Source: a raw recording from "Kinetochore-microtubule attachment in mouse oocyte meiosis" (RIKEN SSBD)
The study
The authors ask how the stability of kinetochore-microtubule attachments is regulated in space and time during meiosis I in mouse oocytes, including the roles of Aurora B/C kinases, bivalent stretching and kinetochore phosphorylation.

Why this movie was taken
It is one of a set of live recordings filed under Figure 7B, and one of two from this session, probably consecutive parts. The archive says AZD1152, an Aurora B/C inhibitor, was added 3 h after nuclear envelope breakdown; the frame of addition is not recorded, the set may include untreated controls, and the stage at the first frame is unknown. Left: confocal fluorescence, maximum projection of 17 planes 1.5 µm apart; green, mEGFP-CENP-C (kinetochores); magenta, H2B-mCherry (chromosomes). Right: transmitted light, middle plane only. Field 30 µm, 0.119 µm per pixel; 149 frames about 5.14 min apart, 0 to 761.3 min; 30 frames are missing and black. Depth is lost in the projection, microtubules are not labelled, bleaching is uncorrected, contrast is fixed for this movie alone, and whole-field jumps are probably microscope re-centring. The recording was not chosen for what it shows and may be uneventful.

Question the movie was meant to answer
How do kinetochores and chromosomes behave over time in an oocyte from the Aurora B/C inhibitor set?

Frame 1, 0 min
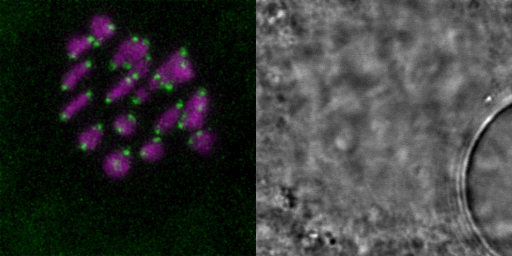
This is a mouse oocyte in meiosis I, when homologous chromosomes, joined by crossovers and arm cohesion into bivalents (20 in mouse), must be pulled to opposite poles. H2B marks the chromatin, and CENP-C marks the kinetochores, where microtubules attach. Each homologue's two sister kinetochores normally act together, so a bi-oriented bivalent is stretched between a kinetochore pair at each end. From other work, the oocyte builds its spindle without centrioles, and early attachments are often wrong or unstable. Aurora B/C phosphorylates kinetochore proteins and destabilises microtubule binding; stretching moves kinetochores away from the kinase and favours stable attachment. AZD1152 asks what happens when that destabilising activity is lost.

The oocyte is now past nuclear envelope breakdown, with condensed, mostly separate bivalents and no nuclear boundary in transmitted light. Several bivalents are elongated and nearly parallel, with CENP-C spots at opposite ends, suggesting that unlabelled spindle microtubules already pull them along a shared axis. Yet the bivalents spread over nearly 20 µm without a clear single plate, which fits prometaphase, although projection may overlay depths. Rounder ones may be viewed end-on or be less stretched. Whether inhibitor is present cannot be told. The large smooth sphere beside the chromosomes is probably an oil droplet from microinjection.

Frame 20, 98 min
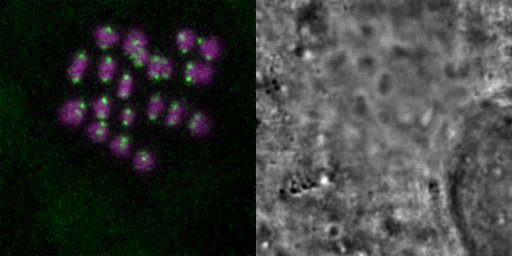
The bivalents remain intact and mostly keep a shared orientation, but their kinetochore pairs look much closer together. Until about 31 min many are long and parallel, with CENP-C spots roughly 4 µm apart at opposite ends. They look shorter by 51 min and are nearly round at 82 min, with spots often less than 2 µm apart over the chromatin, then partly lengthen along a new axis by 98 min.

Because most bivalents change together, the spindle has probably tilted toward the viewing axis, so they are foreshortened and spread like a plate seen nearly face-on. Loss of pulling force could also relax them, and depth lost in projection prevents a clear choice; the partial re-lengthening favours tilt. The broad spread I read earlier as prometaphase could therefore be an obliquely viewed plate. No homologues have separated, so anaphase I has not begun, and nothing here identifies an inhibitor effect.

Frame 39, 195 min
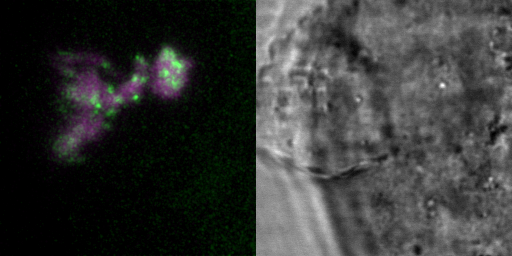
The oocyte has entered anaphase I and is pushing out a polar body, but its chromosomes are not separating cleanly. At 113 min the bivalents are still intact and foreshortened. By 149 min they lie side-on, which supports the earlier tilt reading. At 159–165 min they are drawn out to roughly 7–9 µm, so they are very strongly stretched or homologues are just starting to part, while the cortex beside them begins to bulge.

By 175 min a granule-poor lobe about 20 µm across has formed, and the chromatin is pulled into a streak about 24 µm long: one compact, CENP-C-rich group gathers at the lobe's base while the rest trails into the lobe. At 185–190 min membrane constricts around the base, and the lobe is probably an emerging polar body. Yet a thin strand of chromatin with several kinetochores still joins the two groups, and at 195 min it spans the gap between the compact group in the oocyte and a ragged mass in the lobe. Some chromosomes therefore lag or remain linked, perhaps by uncorrected attachments or unresolved arms. Losing Aurora B/C activity could cause this, but treatment is unconfirmed, projection may exaggerate the connection, and late-moving chromosomes might still clear.

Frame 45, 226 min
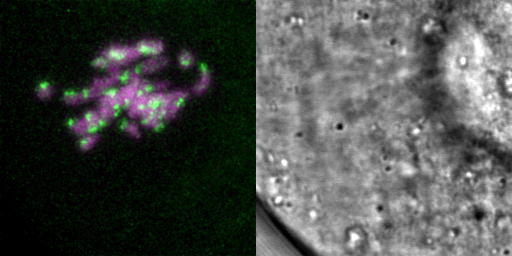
The oocyte retracts its unfinished polar body: the furrow regresses and the chromosomes again share one cytoplasm. The ingrowing fold is lost by 201 min, leaving a blunt peak around all visible chromatin, and the cortex is smooth and round from 211 min. Total H2B signal at 226 min is no lower than before anaphase, which argues against half the chromosomes having left in a polar body at another depth, although a shallower position could also brighten it.

The chromosomes never complete separation. A thin H2B strand still links two groups at 211 min; by 221 min they are bent and joined, and by 226 min they have loosened into one splayed cluster with short rods and a few outliers, apparently farther from the cortex. CENP-C marks many rod ends, but I cannot tell bivalents from separated homologues.

The spindle probably lost its ordered anaphase structure. In other mouse oocytes, a dominant-negative that disables both Aurora B and C lets polar bodies start and then retract, and AZD1152 gives a similar result (PMC3937256). Retraction here therefore fits inhibition, but chromatin trapped in the cleavage plane could also cause it.

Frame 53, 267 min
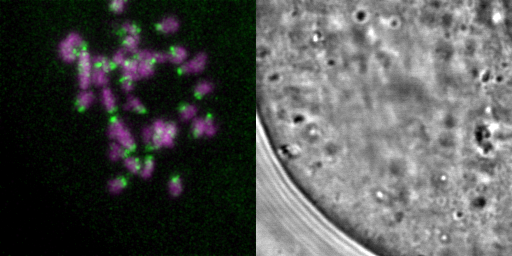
The chromosomes scatter through one undivided cytoplasm without partitioning into two sets. The central mass loosens by 242 min, rods lie in roughly parallel rows at 247 min, and by 262–267 min the chromatin forms an irregular, open array over 20 µm long, though rotation of a flattened group could add to this spread.

Many individual chromosomes now carry CENP-C at one end only. Mouse centromeres lie near chromosome ends, so these are probably homologues freed from their bivalents, which suggests arm cohesion was released at anaphase I although segregation failed. Larger clumps may still be linked or simply overlap.

By 262 min many outer chromosomes point their CENP-C end inward and their arms outward, as if unlabelled microtubules hold the kinetochores toward the interior while arms are pushed out; a monopolar or disorganised spindle would fit. Chromatin stays condensed and no nucleus or new furrow appears, suggesting continued M phase. Aurora B/C inhibition remains possible but unconfirmed.

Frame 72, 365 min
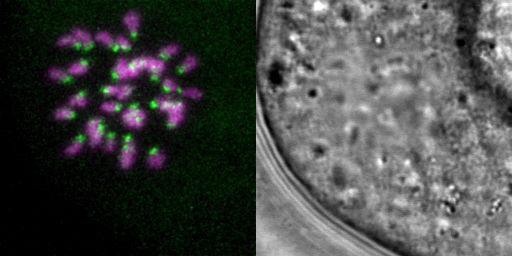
The chromosomes have gathered into one radial array within undivided cytoplasm, with no sign of a second attempt at segregation. At 283 min they are still irregularly spread over about 22 µm. By 334 min they form a rosette about 18 µm across, with most peripheral chromosomes pointing their CENP-C end inward and arms outward. This order largely persists at 365 min, but several chromosomes now gather near the middle into a dense curved bar about 6 µm long, with CENP-C along it.

Microtubules probably hold the centromeres while outward forces push the arms. A monopolar spindle would fit, but so would a ring around a bipolar spindle viewed end-on; the granule-poor cytoplasm here fits a spindle without distinguishing them. The bar could be chromosomes sharing microtubules, still linked, or simply overlapping.

More than 20 chromatin bodies are now distinguishable, supporting separated homologues. Many carry two close CENP-C spots at one end, probably sister kinetochores still held together. A few clumps with spots at both ends could be residual bivalents or overlaps. Continued condensation suggests a meiosis II-like arrest without a polar body; inhibition remains unconfirmed.

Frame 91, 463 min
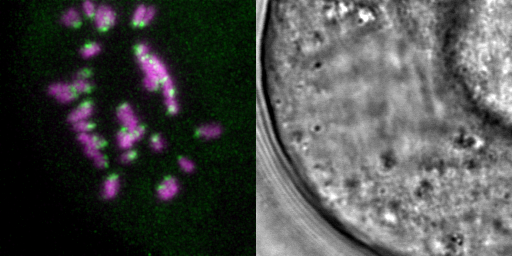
The chromosome array loses its compact radial form and opens into an elongated, hollow arrangement, still without partitioning into two sets. The rosette and its dense central bar persist through 412 min. The bar then swings to lie along the array's long axis by 417–422 min, and the array stretches from about 20 µm to about 27 µm by 437 min. At 463 min it is still about 26 µm long and partly outside the field. Most outer chromosomes still point their CENP-C end inward, including those at both ends of the array. With no full plate visible, this weakens my earlier idea of a simple ring around a bipolar spindle.

The granule-poor cytoplasm now shows faint linear streaks, possibly microtubule bundles, so the chromosomes may be draped around an enlarged, disorganised spindle. The central bar can be followed through these frames: it reaches about 12 µm with neighbours joined to it at 437 min, then remains as a chromatin body 8–9 µm long with CENP-C along it and at its ends, looking pulled taut. It therefore probably holds several chromosomes, still linked or lined up on shared microtubules. Tilting could contribute to the new shape. Condensed chromatin and the absence of a furrow support continued M phase.

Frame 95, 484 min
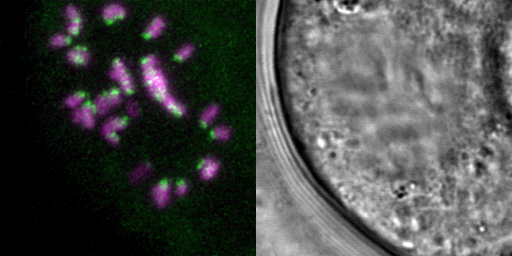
The chromosomes stay in one open array about 25 µm long, and the two elongated bodies inside it now look like real units under tension. The taut body noted at 463 min keeps a length of about 8 µm through 484 min while its side bulge merges into its axis by 478 min. This persistence makes a chance overlap less likely. It carries too many CENP-C spots for one bivalent, so it is probably several chromosomes still linked, or lined up along one microtubule bundle.

Beside it, a rod about 4 µm long shows CENP-C at both ends at 468–473 min and lies nearly parallel, as a residual stretched bivalent would. That would mean some homologues never separated and that opposing pulling forces remain, even without a plate.

Around them, most single chromosomes still point their CENP-C end inward, while smaller clusters regroup within minutes, suggesting continuing forces. Chromatin remains condensed and no furrow appears. Some bodies dim, probably near the edge of the imaged depth, so counts are unreliable.

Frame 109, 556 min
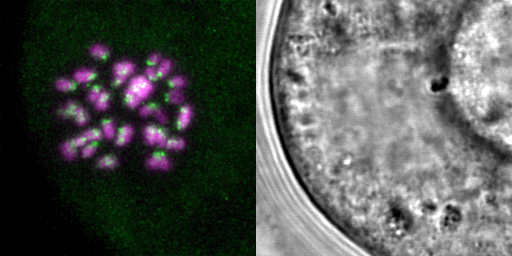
The chromosomes first string out further and then draw back into one compact, roughly round array without partitioning, and the long central body proves to be a changeable group. The array reaches about 30 µm at 504–509 min. Meanwhile, from 494 to 520 min, the central body thickens as neighbours join or overlap it, forming a branched mass with a curved chain of chromosomes trailing from it. By 545 min this has broken up, and at 556 min a bright body only about 4 µm long remains. This weakens my reading of a single taut unit: several chromosomes probably lined up along shared microtubules, though some could still be linked.

The array shrinks to about 16 µm across, mostly after 520 min. The spindle may have contracted, or its long axis may have turned toward the viewer. Rounder chromosomes, many with CENP-C over the chromatin, and loss of the cytoplasmic streaks favour some turning, as does the droplet's shift toward the cortex. Several peripheral chromosomes still point their kinetochores inward. Chromatin remains condensed and no furrow forms, consistent with continued M phase.

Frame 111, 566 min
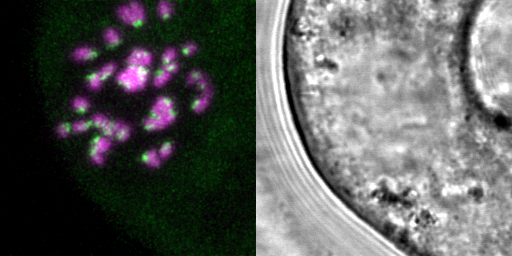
The compact array reopens within about 10 min, still as one unpartitioned set. It grows from about 16 µm to at least 20 µm along the direction parallel to the nearby cortex, with its far edge now cut off by the field. The shrinkage I noted at 556 min was therefore not a lasting collapse. The spindle may be turning back or flexing, and projection cannot separate this from true lengthening.

Outlying chromosomes on two sides still point their CENP-C end inward and arms outward, so the centromeres probably remain held by microtubules while the array changes shape. Inside, chromosomes regroup: the bright central body is larger, a second compact cluster with several CENP-C spots lies beside it, and others form a chain about 8 µm long and a curved, multi-spotted body at the edge. Such rapid reshuffling fits chromosomes sharing microtubule bundles, though overlap or residual links could contribute. Chromatin stays condensed and no furrow forms, consistent with continued M phase; treatment remains unconfirmed.

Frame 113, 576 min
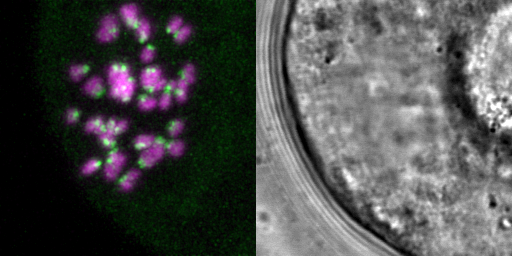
The chromosomes remain one unpartitioned set and keep changing partners within minutes, so the forces on them are active but not sorting them. By 571 min the 8 µm chain and the curved, multi-spotted body have largely broken into shorter units, many with CENP-C at one end. Both were therefore probably temporary alignments or overlaps of separate chromosomes rather than firmly linked ones.

By 576 min several chromosomes meet in small clusters with their CENP-C ends facing one another and arms outward. Their kinetochores may converge on local microtubule foci or share bundles, as in a disorganised or multipolar spindle; chance contact in projection is possible. The array is about 22 µm long and narrows from about 18 to 15 µm, which fits flexing or turning.

A chromatin-poor strip crosses the array but was already present at 566 min, so it is not evidence of new segregation. The bright central body persists, with CENP-C toward both ends, still suggesting a residual linked group or stacked chromosomes. Condensed chromatin and no furrow fit continued M phase.

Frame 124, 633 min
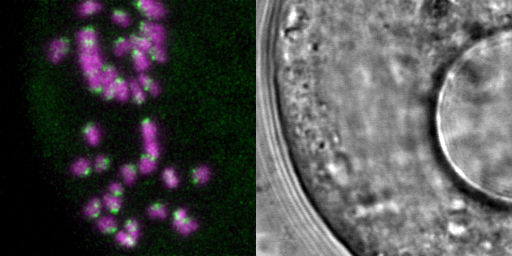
The chromosome array lengthens again without forming a plate or two defined sets. From about 22 µm it reaches at least 27 µm by 607 min and then runs beyond the field. The central body lengthens with it, from about 4 to 8 µm by 597 min, with CENP-C toward both ends, while nearby rods lie roughly parallel to it. This joint change fits the spindle turning back into view, real elongation, or both. It also revives the idea of a persistent central group, which may have been foreshortened at 556 min; stacked chromosomes remain possible.

Elsewhere partners keep changing: a zigzag chain seen at 612–622 min has broken up by 633 min, when the central body instead continues into a curved row. A separate rod about 6 µm long with CENP-C at both ends could be a residual bivalent or chromosomes aligned end to end.

The gap across the array at 633 min follows this reshuffling, so it is not evidence of anaphase. Many peripheral kinetochores still face inward, and condensed chromatin without a furrow fits continued M phase.

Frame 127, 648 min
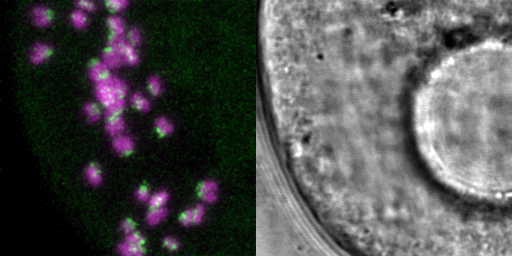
The chromosomes gather into a column along the array's long axis, so forces still align them without sorting them into two sets. The array now crosses the whole field, making it at least 30 µm long, which fits continued spindle lengthening or turning into view.

The curved row breaks up by 638 min, leaving the central body as a compact mass with a side arm. By 643–648 min neighbours line up above and below it, forming a knobbly column over 15 µm long. CENP-C sits at several junctions along the column, including a narrow band at 648 min. Kinetochores of adjacent chromosomes may meet there on shared microtubules, though projection could stack them.

The 6 µm rod shortens by 638 min and is no longer distinct at 643 min, which weakens my residual-bivalent reading. The chromatin-poor gap has shifted and persists, but separate, unequal clusters and no furrow argue against anaphase. Kinetochores of many outer chromosomes still face inward, and chromatin remains condensed.

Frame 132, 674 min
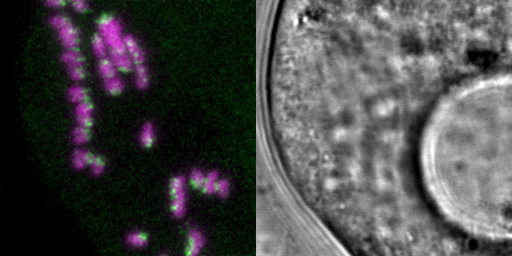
The chromosomes keep rearranging without partitioning, but now settle into rows, as if lining the outside of a spindle. By 658 min the 15 µm column has broken up, leaving a compact central body, so it was a temporary alignment. Chromosomes on the cortical side draw into line by 669 min, and by 674 min form a nearly continuous row about 17 µm long and parallel to the cortex. Most carry CENP-C on the inward side, with arms toward the cortex. Across the chromatin-poor interior, a short row has many kinetochores facing back toward them. Microtubules between the rows probably hold the centromeres while arms are pushed outward; turning of the array could also bring an existing sheath into edge view.

The central body lengthens to about 8 µm and resolves into roughly three parallel strands, so it is a bundle of several chromosomes, though residual links remain possible within its brightest strand. Elsewhere, a chain present at 669 min rearranges within 5 min. Condensed chromatin and no furrow still fit M phase.

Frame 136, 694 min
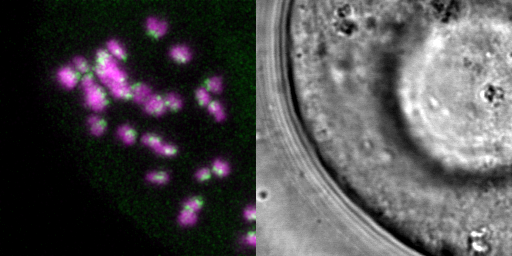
The cortical row lasts only minutes: the chromosomes break out of it and spread into an open array, still not sorted into two sets. By 679 min the row splits into groups of one to a few, and by 684 min some bunch beside the central body while others scatter away from it. This weakens my reading of the row as a settled layer along the spindle.

By 694 min many chromosomes are short and round with CENP-C over the chromatin, and several overlie the droplet, which now lies closer to the cortex. The array, or the oocyte around it, has therefore probably turned in depth; a focus change may contribute.

The central bundle's parallel side strands are lost by 694 min, but its brightest strand persists, about 6 µm long with CENP-C toward both ends, so residual links remain possible. A new chain extends from it. Beside it, several kinetochores face one another, as at 576 min, suggesting a local microtubule focus. Condensed chromatin and no furrow still fit M phase.

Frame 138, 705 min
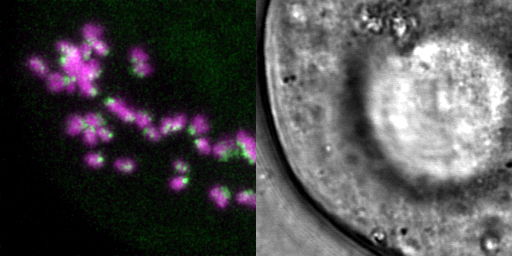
The chromosomes keep regrouping around local kinetochore-facing centres, still without sorting into two sets. Cortex, droplet and chromatin shift together by about 3 µm, so some chromosomes at the field edge have simply come into view.

Relative to that shift, the central strand stays in place, about 6 µm long with CENP-C at its inner end, but neighbours now crowd it into a ragged cluster. Beside it, four or so chromosomes form a small rosette about 5 µm across, most with kinetochores facing its middle and arms outward. This strengthens the idea of local microtubule foci, as in a disorganised or multipolar spindle, though projection could bring them together.

The chain has detached from the central cluster and extends for nearly 20 µm toward the field edge. It begins with a rod about 4 µm long with CENP-C at both ends, which could be a residual bivalent or two chromosomes with their arms abutting. Condensed chromatin and no furrow still fit M phase.

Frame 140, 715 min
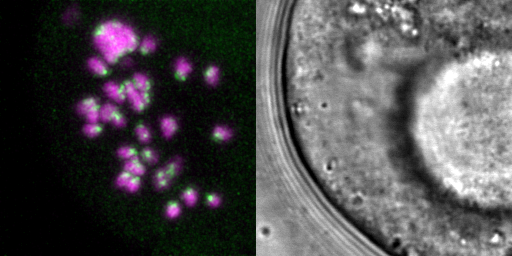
The chromosomes redistribute within 10 min from a long chain into a broad, open array, again without sorting into two sets. The nearly 20 µm chain has gone, leaving mostly single chromosomes and small clusters spread over roughly 22 by 17 µm, so it was another temporary alignment or edge view. Many bodies are now short and round with CENP-C over the chromatin, and the droplet lies several micrometres farther from the cortex. The array or oocyte has therefore probably turned in depth; a focus change may add to this.

The ragged cluster and its bright strand probably correspond to the compact mass about 5 µm across, with CENP-C mainly around its rim. It could be linked chromosomes seen end-on or a tight pile of separate ones. The small rosette cannot be followed confidently, but nearby clusters still have several kinetochores close together. Chromosomes at the edge nearest the field's lower cortex mostly point CENP-C inward, suggesting microtubules still hold them. Condensed chromatin and no furrow fit continued M phase.

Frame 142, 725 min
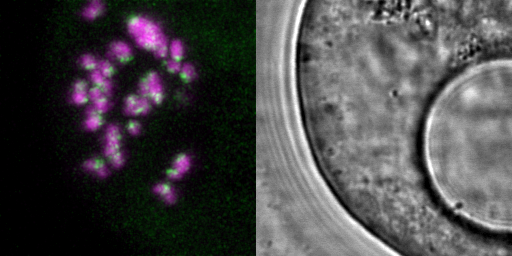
The chromosomes draw together from a broad scatter into a loose ring around a few central ones, still as one undivided set. By 725 min a column about 8 µm long has formed on the cortical side, and three chromosomes gather opposite it; many in both groups, and a single one between them, point their CENP-C end toward the interior. Microtubules probably hold these centromeres while arms are pushed out, as in the earlier rosette.

The compact 5 µm mass shows a side strand at 720 min, then lengthens to about 6–7 µm with CENP-C near both ends. This favours my end-on reading at 715 min: it is probably the persistent linked or bundled group turning back into view. The droplet's edge also sharpens, so turning or a focus change probably explains part of the rearrangement, including a chromosome near the droplet fading.

Two chromosomes remain apart with their kinetochores facing each other, perhaps sharing a local focus. Condensed chromatin and no furrow still fit M phase.

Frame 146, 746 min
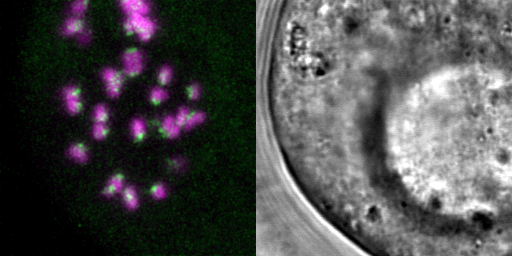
The chromosomes open from the loose ring into a broad array of mostly single bodies and small groups, still without sorting into two sets. The cortical column breaks up by 730–736 min, and a branched chain that curves around a chromatin-poor middle at 741 min has dispersed by 746 min, so these groupings were again temporary. The pair I suggested shared a local focus has also parted by 741 min, which weakens that reading.

Several outer chromosomes still point their CENP-C end inward, as if microtubules hold their centromeres. The droplet's edge blurs as cortex and droplet shift, so a change of depth or turning probably exaggerates the spreading.

The bright persistent group stays compact but moves partly out of the field, so its fate cannot be followed. Next to it, a body about 3–4 µm long has CENP-C at both ends at 741–746 min; it could be a residual bivalent or two overlapping chromosomes. Condensed chromatin and no visible furrow fit continued M phase; inhibition remains unconfirmed.

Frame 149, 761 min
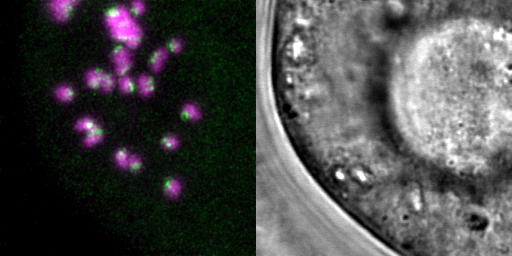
The chromosomes end the recording as one unpartitioned set, still regrouping within minutes. By 756 min several on the cortical side line up in a chain with CENP-C along its axis, but by 761 min it has split into two pairs, one with its kinetochores close together. Meanwhile single chromosomes spaced out at 756 min gather below the bright persistent group. Shared microtubules could drive both changes, although dim bodies brightening and the droplet shifting suggest that depth changes contribute.

The bright group comes back into view, about 6 µm long with CENP-C mainly near its inner end and along one side, so it has not resolved into single chromosomes. The 3–4 µm body beside it still carries CENP-C toward both ends, making a residual bivalent somewhat more likely.

After the failed anaphase, the oocyte has shown no lasting polar body, stable plate or nucleus in the imaged volume for over 9 h. Chromatin remains condensed, consistent with prolonged M phase. Loss of Aurora B/C activity would fit, but treatment remains unconfirmed.

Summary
In meiosis I, microtubules pull the two homologues of each bivalent toward opposite poles. Anaphase then removes arm cohesion, and the cortex pinches off one set as a polar body. H2B shows the chromosomes here, and CENP-C shows where microtubules would attach. At 0 min many bivalents are stretched along a shared axis, with CENP-C at opposite ends. They look shorter by 82 min, probably through spindle tilt. Anaphase begins at about 159–175 min, as a lobe about 20 µm across, probably an emerging polar body, pushes out with chromatin still bridging its base. The polar body is retracted by 201–211 min, and the chromosomes rejoin and scatter by 267 min. Many then carry CENP-C at one end only, so they are probably separated homologues. They form a radial array by 334 min, with kinetochores inward and arms outward. Until 761 min they open, line up and regroup without a lasting plate or two sets, although turning exaggerates some changes. Chromatin stays condensed and no nucleus appears, consistent with continued M phase.

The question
The movie partly answers the question. It clearly shows stretched bivalents (0 min), incomplete anaphase with bridging chromatin (175–211 min), polar-body retraction (195–211 min), and one unpartitioned chromosome set thereafter (365, 576, 694 and 761 min). Kinetochores often face inward, and chromosomes change partners within minutes, suggesting that microtubules still act on them without sorting them. The movie does not show whether attachments are correct or abnormally stable, because microtubules are unlabelled and depth is lost. In other work, disabling Aurora B and C together gives retracted polar bodies and separated univalents, resembling AZD1152 treatment (PMC3937256), so inhibition would fit. A second oocyte of the set enters anaphase at a similar time in its own recording (about 180 min), parts two clean groups, extrudes a polar body and later gathers its chromosomes compactly, so imaging alone need not cause this failure. Treatment of either oocyte is not stated, so cause remains open.

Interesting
1. Homologues seem to separate without being partitioned. After 262 min many chromosomes carry CENP-C at one end, often as two close spots (365 min). About 40 spots are resolved before anaphase and more than 50 from 237 min, whereas one homologue set would have at most 40, so more than one set remains. Arm cohesion was probably lost while sister centromeres stayed joined. I am moderately sure. Chromosome spreads stained for REC8 and counts in three dimensions would test this.

2. One bright group gathers in the centre at about 365 min and can be followed through most later frames; it lengthens and shortens but never clearly resolves by 761 min. It could contain linked chromosomes, perhaps the source of the anaphase bridge, or a bundle on shared microtubules. I am unsure, because it cannot be traced back to the bridge. Tracking in depth, chromosome-specific FISH and cutting it with a laser would help.

3. The array's length swings widely: about 18 µm at 334 min, about 30 µm at 504–509 min, 16 µm at 556 min and at least 30 µm again by 648 min. The spindle may grow or lose its poles during prolonged M phase, or a long array may turn in and out of view. I am fairly sure of the rearrangement, less of its cause. Labelled tubulin and pole markers, imaged in three dimensions with matched controls, would distinguish growth from turning.

